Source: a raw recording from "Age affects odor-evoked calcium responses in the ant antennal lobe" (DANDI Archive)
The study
The authors image calcium in the antennal lobe of living clonal raider ants (Ooceraea biroi) to ask whether odour coding differs between ants about two weeks old (nurse-like) and about two months old (forager-like). Ants received five general odorants, two alarm pheromones or paraffin oil solvent; odours were at 3% or 48%.

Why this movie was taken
It is one of many trials in that comparison, not chosen for what it shows. A 61-day-old line B worker received 3% propionic acid, a general odorant, triggered from 2.4 to 7.4 s. GCaMP6s (brighter when calcium rises) is in the axons of Orco-positive olfactory sensory neurons in the glomeruli. Two-photon, right lobe; up lateral, right anterior, though the picture may be rotated or mirrored. Top row: mean of 4 planes, 25-70 µm deep; bottom: 4 planes, 85-130 µm. Left: fluorescence; right: dF/F against the first 3 volumes (dark grey none, brighter a rise, black a fall). 40 volumes, 1.21 s apart, 0-47.18 s; 0.385 µm per pixel. Only 8 of 33 planes are used, so some glomeruli are missed. Planes are aligned in x and y only: depth shifts can cause flicker or mottling, and bleaching slow dimming.

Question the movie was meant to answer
Does calcium in the sensory axons change around the odour pulse, and if so where, when and for how long?

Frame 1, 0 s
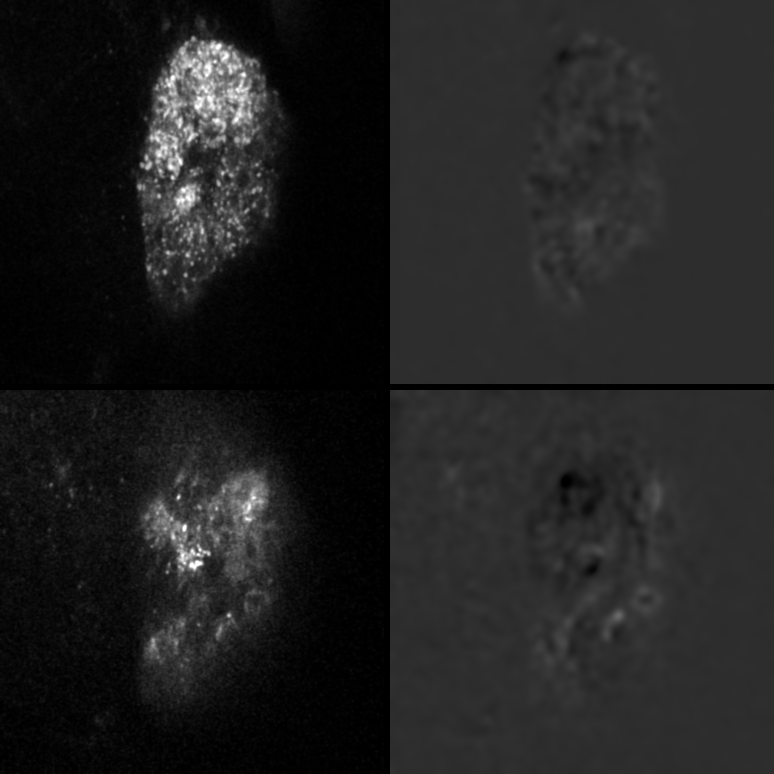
The antennal lobe of this ant is at rest, about two seconds before the propionic acid pulse. Its input comes from olfactory sensory neurons, whose cell bodies lie in the antenna. In insects generally, Orco pairs with a tuning odorant receptor to form an odour-gated cation channel. Opening it depolarises the neuron, spikes travel down the axon, and calcium enters the terminals, driving transmitter release onto projection and local neurons. Axons sharing a receptor generally converge on one glomerulus, so an odour should appear as a set of glomeruli whose GCaMP6s brightens. Raider ants have roughly 500 glomeruli.

Resting GCaMP6s already outlines the terminals: they pack the superficial lobe as dense puncta, grouped into clusters with darker gaps between them. Deeper, labelled axons are patchier, and one small ring fits terminals lining a glomerulus's outer shell. Brightness here reflects indicator amount and terminal density as well as calcium.

No glomerulus stands out as active. dF/F is nearly flat, as expected for a volume within its own baseline; the small deep dark and bright patches are probably slight depth shifts. Acids are often detected by Orco-independent ionotropic receptors in other insects, so a sparse or weak response to 3% acid is possible.

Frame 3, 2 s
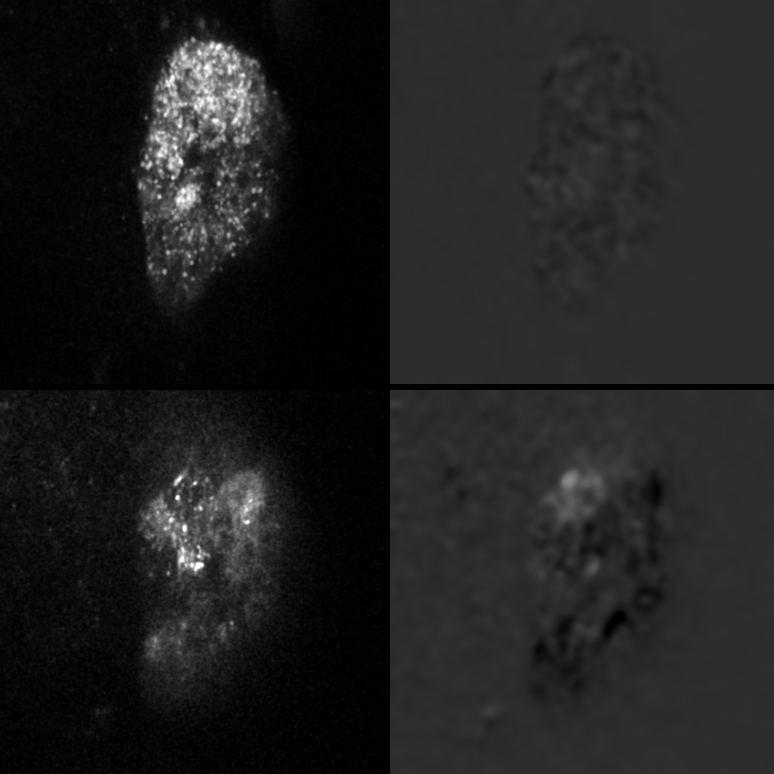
The sensory axons are still at rest: this volume starts just as the odour is triggered, leaving almost no time for propionic acid to reach the antenna and drive spikes. The superficial terminals keep the same puncta and clusters, with flat dF/F, so no glomerulus there has taken in calcium detectably.

The deep lobe changes, but probably by moving. Sharp new puncta appear among the deep axons in the upper part of the lobe, while the small ring and the axon patches below it fade together. A glomerular response should brighten terminals already in place; swapping one set of structures for another better fits the brain shifting in depth, perhaps as muscles or haemolymph pumping push on it. A local calcium rise in the upper patch cannot be fully excluded.

All three volumes form the baseline, so the deep reference now mixes these two positions. The same sites' opposite dF/F at 0 s partly mirrors this shift, and later deep changes need caution.

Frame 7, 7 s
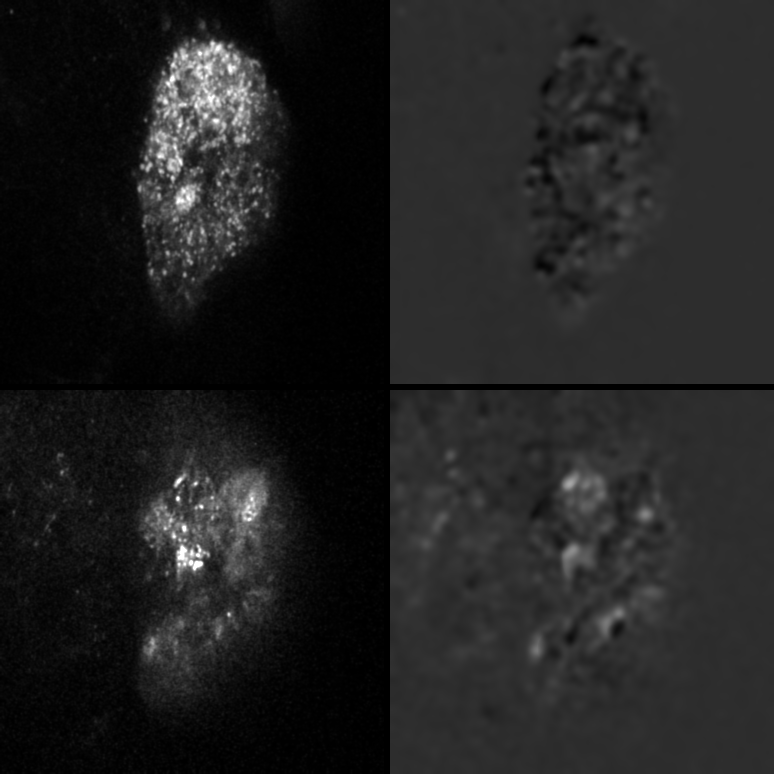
Through most of the propionic acid pulse, the superficial Orco-positive axons show no clear glomerular response, but one deep cluster is a tentative one. Superficial terminals keep their puncta, and by 4 s dF/F has broken into fine mottling across the lobe, which eases by 6-7 s. In flies, local neurons can suppress sensory terminals (PMC4994068), but that should darken whole glomeruli; this grain is finer, so a small depth shift is likelier.

The upper deep patch peaks at 4 s, then wavers from volume to volume. It was already bright at odour trigger, so the acid probably did not start it, though a small added response is possible.

The best candidate is the posterior margin of a dense knot of axon puncta below that patch. Its GCaMP6s climbs to about 15-25% above baseline at 5-6 s and 25-35% at 7 s, while its puncta keep nearly the same arrangement, as a calcium rise in terminals already in place should look. The lower axons and specks outside the lobe brighten only at 7 s, so that movement cannot explain the earlier rise. However, other deep sites that follow depth shifts change by as much, so calcium is possible rather than shown.

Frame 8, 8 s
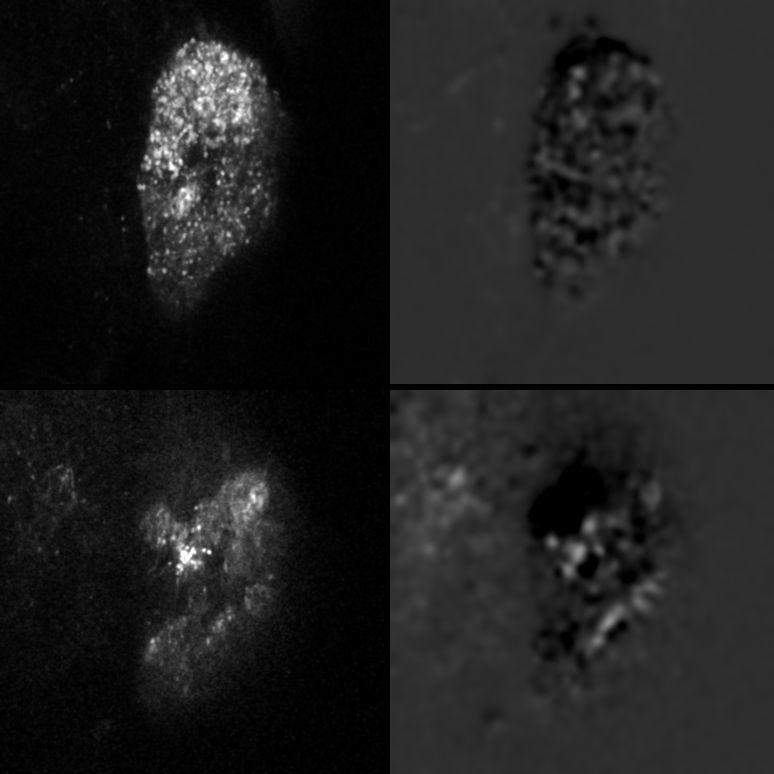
The brain probably shifts sharply in depth just after the odour ends, and this hides any calcium decay in most sensory axons. The upper deep axon patch, still full of bright puncta at 7 s, disappears within one volume and leaves a dark gap about half as bright as baseline. Falling calcium should dim those terminals toward their resting glow, and GCaMP6s usually takes a second or more to fade, so loss of the structure itself fits tissue leaving the imaged planes.

Other parts of the brain change with it: fine fibres outside the lobe brighten further, having begun to appear at 7 s, the superficial lobe's upper edge darkens, and the lower deep axons form bright and dark stripes. A movement by the ant may be the cause, but one offset cannot link it to the odour.

The candidate cluster stays bright along the knot's posterior margin, while the knot's anterior puncta rearrange and dim. Its brightness now mixes any remaining calcium with movement, so this volume neither confirms nor removes the rise that began before the shift.

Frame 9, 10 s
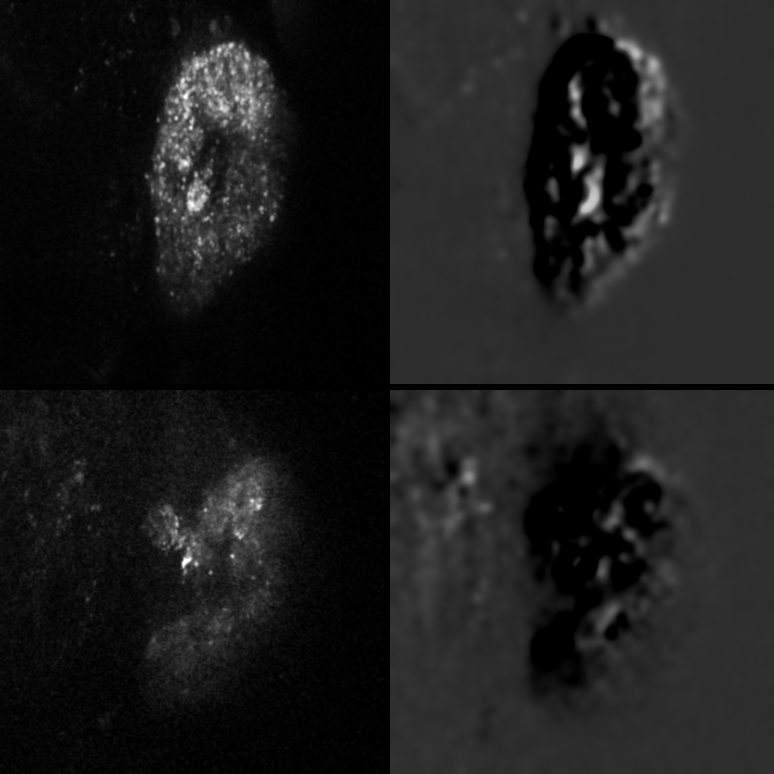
The ant's antennal lobe is now strongly displaced, so this volume says little about calcium in the sensory axons. The superficial lobe has slid about 4 µm, near a tenth of its width, toward the nominal anterior side, and the deep knot of axons only about 1-2 µm, so the tissue is probably tilting or shearing. dF/F falls below baseline across most of the lobe and rises along the edge it moved into.

A compact cluster of terminals, probably one glomerulus, travels with the lobe, and its bright crescent lies on the leading side, where its puncta now cover a formerly dark gap. A calcium rise should brighten the cluster in place. Widespread inhibition after the odour would not produce the bright leading edge.

The central gap also widens and the deep axons blur, so depth has probably changed too. Muscle contraction in the ant, or movement of its gut or haemolymph, could push the brain this way, but the cause is not visible.

The deep candidate cluster loses most of its puncta, but this cannot be read as recovery from propionic acid.

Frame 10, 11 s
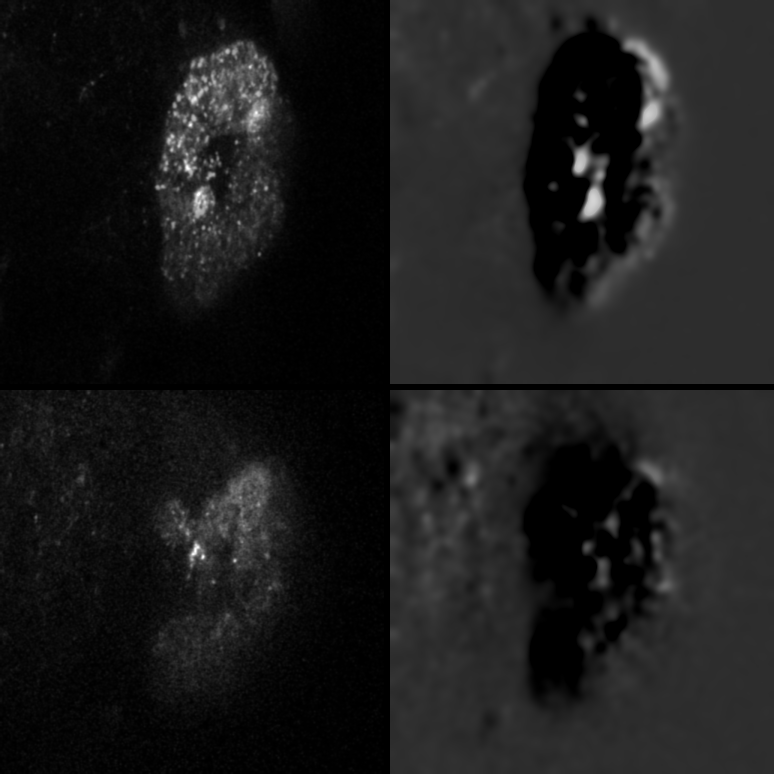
The antennal lobe is still being displaced: its superficial part slides about 2 µm further toward the nominal anterior side, more slowly than in the last step, while the deep knot of axon terminals now moves about 3 µm anteriorly and as far laterally. Depth is probably changing too. Superficial axon terminals become sparser, with separate sharp puncta where they were densely packed, while the central gap opens wider and new puncta appear within it. Deep axons lose most of their fine texture, leaving the knot small and bright. Both sets of planes may now be cutting deeper tissue, though this is a guess.

The compact cluster, probably one glomerulus, moves with the lobe and keeps its shape. A second compact cluster now stands out near the leading edge, where terminals were diffuse before. GCaMP6s could be reporting a late calcium rise there, but onset almost 4 s after the odour ended, amid such rearrangement, better fits another glomerulus entering the planes. The near-total dF/F loss likewise reflects lost alignment with baseline, not demonstrated inhibition.

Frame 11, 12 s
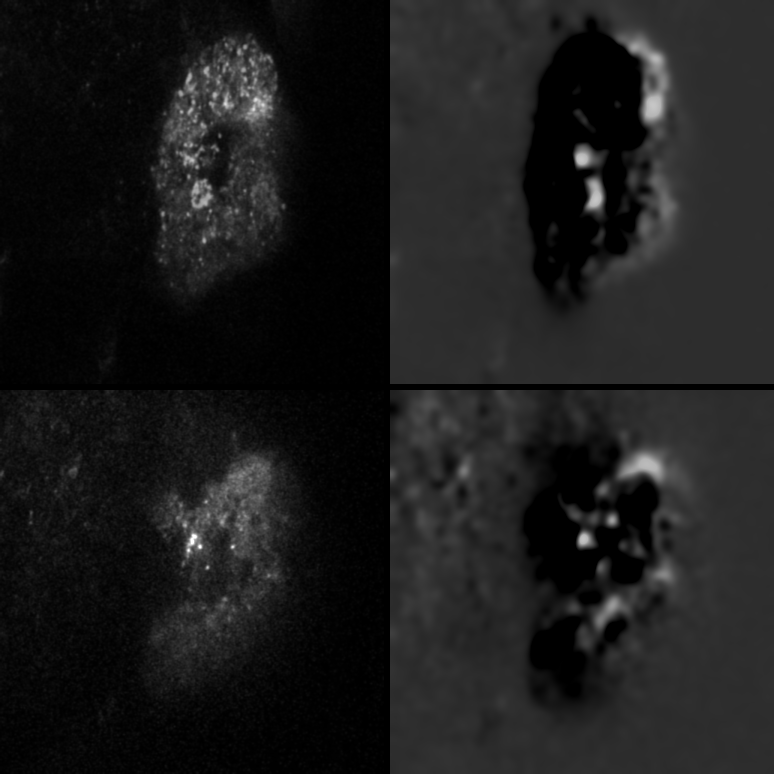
The antennal lobe is still moving, but its superficial part changes direction: the slide toward the nominal anterior side has nearly stopped, and it now shifts about 2-3 µm toward the nominal lateral side, joining the lateral drift that the deep axons began at 11 s. The small deep knot of axon terminals moves about 4 µm the same way, so the tissue is being carried largely as one piece. The new dF/F crescent at the deep lobe's lateral tip fits terminals moving into formerly dark space, rather than calcium entering one glomerulus.

Depth is probably changing as well. The compact cluster's terminals now form a ring around a darker core, as if cut at another level, and the upper superficial puncta are drawn out, perhaps because the ant moved during the volume.

The second cluster near the leading edge blends into its neighbours within one volume, which favours a glomerulus crossing the planes over a late calcium response. No response to propionic acid, or recovery from one, can be separated from this motion.

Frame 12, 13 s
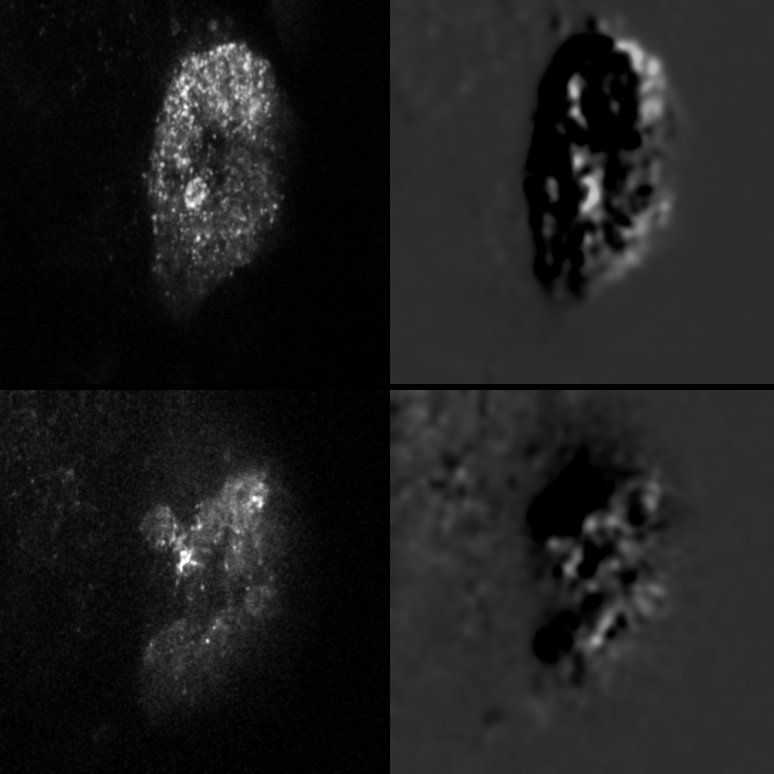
The antennal lobe begins to recoil: its slide toward the nominal anterior and lateral sides partly reverses, and the tissue comes back into sharper focus. The deep knot of axon terminals moves medially and slightly posteriorly, and the dF/F crescent at the deep lobe's lateral tip breaks up, supporting the reading that it was displaced tissue rather than calcium entry. The superficial compact cluster moves less and mainly posteriorly, so the lobe is probably tilting or changing depth as well as sliding.

Superficial puncta are denser and rounder, and the compact cluster is now a crisp ring, as expected if terminals line one glomerulus's outer shell. In the deep planes, a rounded, glomerulus-sized patch appears beside the knot, which looks larger and star-shaped, and puncta light up near the lateral tip. These arrive together about 6 s after the odour ended, so tissue re-entering the planes explains them better than a delayed response to propionic acid. Much of the lobe still reads below baseline, so realignment is incomplete.

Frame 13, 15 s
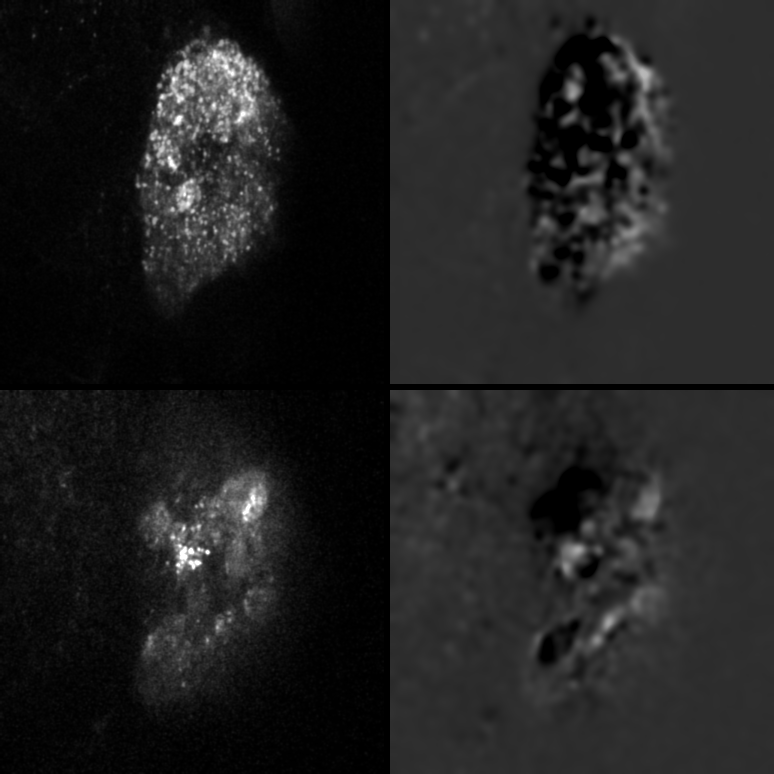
The antennal lobe keeps recoiling, and its superficial part is now within about 1 µm of its resting position. Its outline and the compact cluster slide posteriorly together, so the dark dF/F band along the posterior edge breaks into mottling and the cluster's bright crescent fades. That reversal supports displaced terminals, not calcium entry, as the crescent's source. The cluster is also less ring-like, as if cut at another level.

The deep lobe hardly slides, so the tissue is probably tilting or still changing depth. The star-shaped knot resolves into many separate axon puncta, and several rounded, glomerulus-sized patches sharpen nearby. At the knot's posterior margin, the candidate cluster returns with its puncta close to their earlier arrangement and about 30% above baseline, much as at 7 s. Calcium may therefore have stayed high there since the pulse; other ants' glomeruli can return slowly to baseline over several seconds (PMC2841603). A changed depth could also brighten it, because the upper deep axon patch remains missing.

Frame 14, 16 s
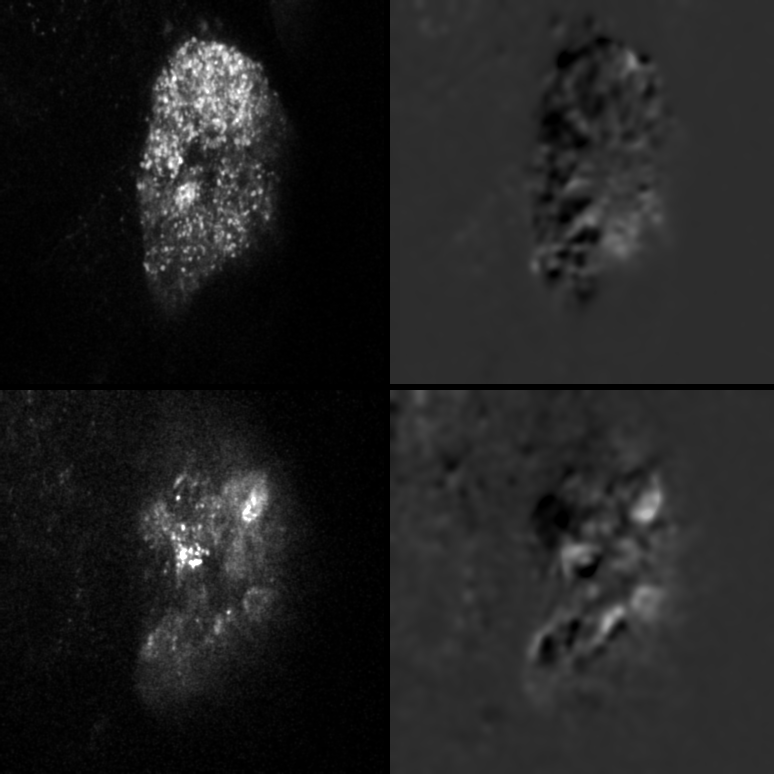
The antennal lobe largely settles back toward its resting depth, most fully in its superficial lateral half. Axon terminals there are densely packed again, and dF/F jumps from deep loss to near baseline within one volume. So rapid a return across many glomeruli supports displacement, rather than inhibition or bleaching, as the cause of the earlier loss. The posterior side still reads low, and paired bright and dark edges remain around the compact cluster, so the fit is incomplete, probably through residual tilt.

Deeper, fine puncta reappear in the gap left by the upper axon patch, which now reads much closer to baseline, though the patch is only partly back. The knot keeps its place with a bright-dark pair, as expected from an offset under 1 µm. Allowing for that offset, its terminals still read roughly 10-25% above baseline, brightest at the posterior candidate margin, so some lingering calcium remains possible.

Two rounded, glomerulus-sized patches on the deep anterior side stay above baseline, as does a diffuse superficial anteromedial area. A slow calcium rise is possible, but they emerged during the movement, more than 5 s after propionic acid ended, so residual displacement is likelier.

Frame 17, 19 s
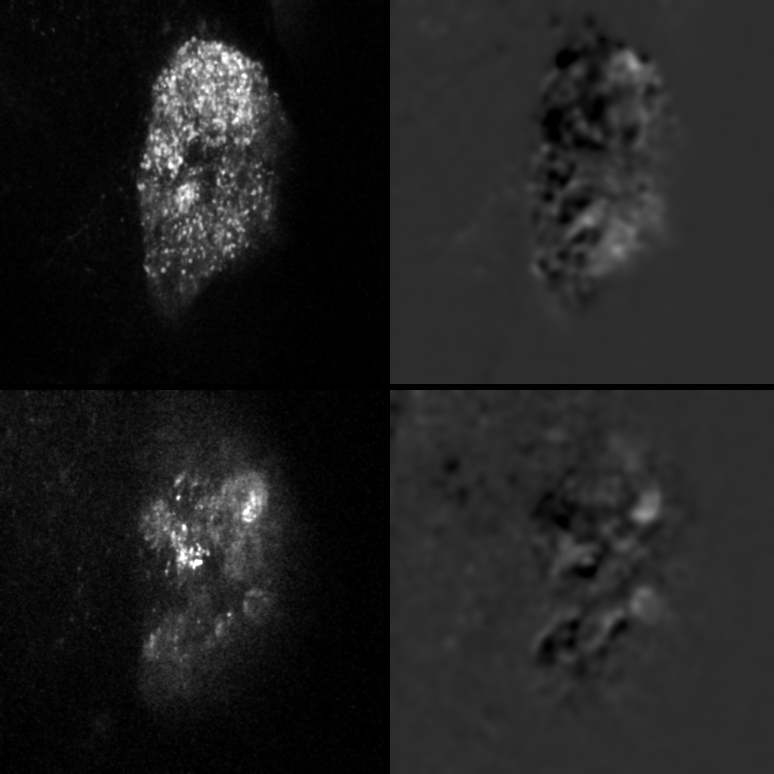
The antennal lobe has stopped sliding but has not locked back into its resting position; it now hovers near it, with small depth changes. Its outline, compact cluster and deep axon knot hold their places, yet the superficial lateral half, near baseline at 16 s, turns patchily dark by 19 s while its anterior side brightens. Loss on one side with gain on the other, broken up at the scale of puncta, fits a slight tilt better than inhibition of whole glomeruli.

The candidate margin of the deep knot declines gradually, from about 30% above baseline at 16 s to about 15% at 19 s, with its puncta in place. A fading calcium signal would look like this, but so would slow settling in depth.

The two deep anterior patches and the superficial anteromedial area dip together at 17 s and rebound at 18 s, as a shared wobble would produce; by 19 s the deep patches weaken while the superficial area strengthens. One deep patch shows as a faint ring, probably a glomerulus's outer shell. Slow calcium elevation in these terminals remains possible, but almost 12 s after propionic acid ended, nothing ties these patches to the odour.

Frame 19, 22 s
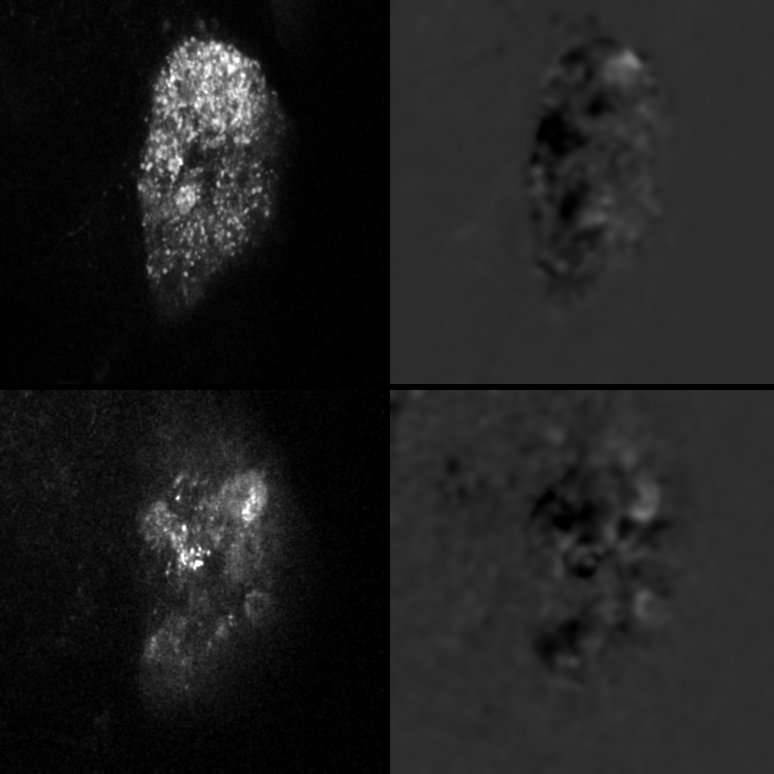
The antennal lobe hovers at 21 s, then makes another small adjustment by 22 s that brings the superficial axon terminals closer to their resting alignment. The fine dF/F mottling there smooths out, and the anteromedial area that brightened by 19 s falls to about baseline within one volume. Because the lobe's outline stays put while the compact cluster refills into a rounder, fuller glomerulus-like body, a slight depth or tilt change is likelier than calcium clearing from many terminals at once.

The candidate margin of the deep knot reaches baseline in the same step, from about 10-15% above it at 21 s. Its slow fall since 16 s fits a fading calcium signal, but this last drop comes with the adjustment, so at least part of it is probably movement.

What remains is coarser: a bright patch at the anterolateral edge and dark patches along the posterior side, roughly glomerulus-sized. The 19 s argument against inhibition, based on punctate texture, is therefore weaker here, although residual depth offset can also produce such patches.

The two deep anterior patches thin to crescents, as shells of slightly displaced glomeruli would. More than 14 s after propionic acid ended, none of these patches is tied to the odour.

